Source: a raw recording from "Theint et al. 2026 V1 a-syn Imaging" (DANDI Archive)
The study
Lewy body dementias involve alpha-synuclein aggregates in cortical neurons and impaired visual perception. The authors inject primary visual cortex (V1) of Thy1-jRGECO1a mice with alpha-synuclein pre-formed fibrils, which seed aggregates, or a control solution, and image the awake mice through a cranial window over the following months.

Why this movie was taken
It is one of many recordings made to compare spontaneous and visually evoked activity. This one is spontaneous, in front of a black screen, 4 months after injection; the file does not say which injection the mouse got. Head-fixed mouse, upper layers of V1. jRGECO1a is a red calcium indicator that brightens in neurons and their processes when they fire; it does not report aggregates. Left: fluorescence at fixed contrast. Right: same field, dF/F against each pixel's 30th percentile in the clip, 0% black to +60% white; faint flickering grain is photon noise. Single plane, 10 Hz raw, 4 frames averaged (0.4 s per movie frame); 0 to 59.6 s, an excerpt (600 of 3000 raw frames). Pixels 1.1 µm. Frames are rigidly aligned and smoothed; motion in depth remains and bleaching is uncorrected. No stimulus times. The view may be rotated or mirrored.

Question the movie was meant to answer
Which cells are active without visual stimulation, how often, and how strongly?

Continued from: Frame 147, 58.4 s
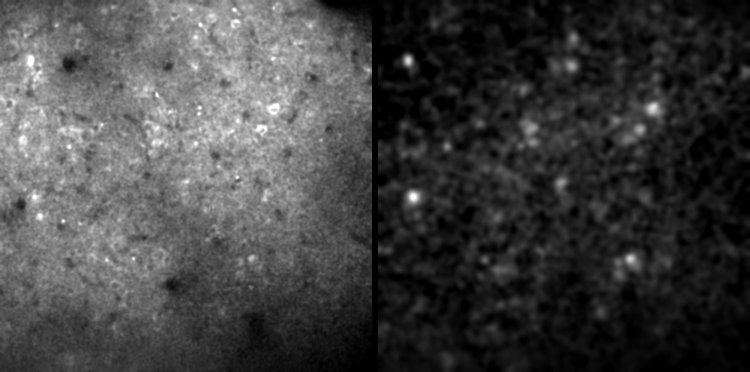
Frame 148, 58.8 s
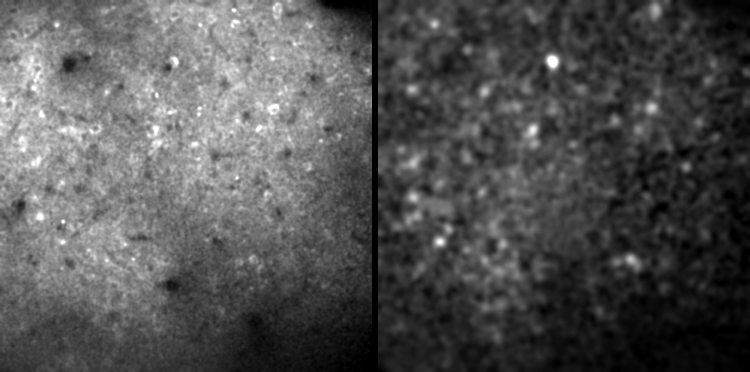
The lapse gives way to a strong shared surge in which a new neuron fires hard. Neuropil reaches about 14% above its quiet level, as high as at 0.4 s, and more somata stand out than in any frame so far. A rebound of common synaptic drive after the silence at 58.0 s fits this, perhaps with arousal. The rise is stronger on the left, about 16%, but still 10 to 12% on the right, so it spans the whole field.

The new soma, in the upper field beside a dark vessel gap, goes from near baseline to nearly 90% above its surroundings within 0.4 s and is conspicuous in the raw image too, so a burst of spikes is likely. A compact lower-left soma also flares, and the upper cell of a mid-field pair brightens in place.

Other cells wane: the lower of the two left-margin somata and the ringed upper-right soma dim in place, and the upper left-margin soma falls to about a quarter, all within the speed of calcium clearance. The resting structure matches its usual form less well than in most frames, so some tissue movement, common in an aroused animal, may have altered individual signals.

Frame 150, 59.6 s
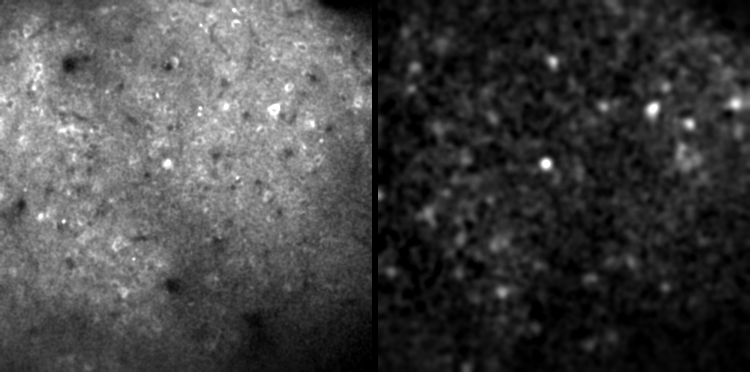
The excerpt ends in an active state, with many neurons firing above neuropil that is still about 8% raised, unlike its quiet start. The clearest response is a mid-field soma that appears at 59.2 s and stays about 65% above its surroundings at 59.6 s, in the raw image too. It lies where the neighbour lit up at 57.6 s, so this neuron has probably fired again, now for longer. In the upper right, one soma peaks at 59.2 s and dims in place to a ring, as expected while calcium is cleared. Its neighbour, apparently the ringed cell of 58.4 s, then brightens, which supports repeated firing.

The new upper soma of 58.8 s falls by more than half at 59.2 s and partly recovers at 59.6 s. A second, smaller burst would explain that, although a small tissue shift remains possible. The compact lower-left soma and the mid-field pair fade over two frames at a pace that clearance allows.

By 59.6 s the strongest somata lie mostly on the right, and neuropil is slightly higher in the upper right, but it remains raised across the field, so the shared drive has weakened rather than ended.

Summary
Upper-layer V1 neurons integrate recurrent, thalamic and arousal-related input. Spikes admit calcium, which brightens jRGECO1a, while neuropil reports pooled activity in dendrites and axons. Without visual stimulation small, changing sets of neurons fired in turn while shared neuropil activity rose and fell by up to 14%. More somata were active when neuropil was high: surges at 0.4, 8.8, 47.2 and 58.8 s engaged some twenty or more, and a further group fired at 36.4 s. Yet neuropil could also rise without recruiting many cells (16.0 s), and cells could fire while it was low (42.4 s). Strong single-cell responses included a lower-left soma active from 8.8 to about 12 s, flares at 7.6, 47.2 and 58.8 s, and one cell that burst at 48.8 and again at 50.8 s. At 2.4, 17.2, 26.8, 42.0 and 58.0 s neuropil dropped 8 to 14% below its quiet level for about a second or less and almost all somata fell silent; shallower dips came at 6.0, 20.8, 50.0, 51.6–52.0 and 56.4 s. Compact spots kept their brightness and the tissue kept its form, so brief collective losses of synaptic drive explain this better than displacement or dimmed light. The excerpt ended active, with neuropil about 8% raised.

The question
Largely, for this plane. About ten somata usually stand more than 18% above their surroundings at once, from one or two in the deepest dips to about 28 at 58.8 s. Most strong responses last 0.4 to 1 s, a few up to about 4 s. Roughly 180 sites gave at least one clear response and more than a third of these repeated; an upper-right soma responded about ten times, including 9.2, 48.8, 50.8 and 59.2 s. Strong responses range from 30% to about 90% above the surrounding neuropil. These are counts of local signals, not spikes. The resting image changes slightly near 9, 37–39 and 58–59 s, so small focus shifts may affect some cells then, and 60 s is short for stable rates. The movie cannot show any effect of alpha-synuclein.

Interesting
First, collective dips punctuate the activity. The five deep ones are 10 to 16 s apart and do not speed up. Spontaneous switches in synaptic drive or arousal could cause them; I am fairly confident they are neural, not of the trigger. Record locomotion, pupil and local field potential with a calcium-insensitive reference marker.

Second, about half the neurons strongly active at 9.2–11.6 s fire together again at 36.4–38.8 s, far above chance. They may form an ensemble re-engaged by arousal, though a return to the same focal plane could contribute; confidence is moderate. Test with volumetric imaging over longer recordings, then photostimulate members.

Third, compact spots stay bright at fixed sites, even at 17.2 s. They could be indicator trapped in lysosomes, known for jRGECO1a (PMC4846379) and these mice (PMC6181368), or lipofuscin. Their persistence is clear, their identity is a guess, and they cannot be called synuclein aggregates. Compare emission spectra, then stain the same tissue for LAMP1 and phosphorylated alpha-synuclein.

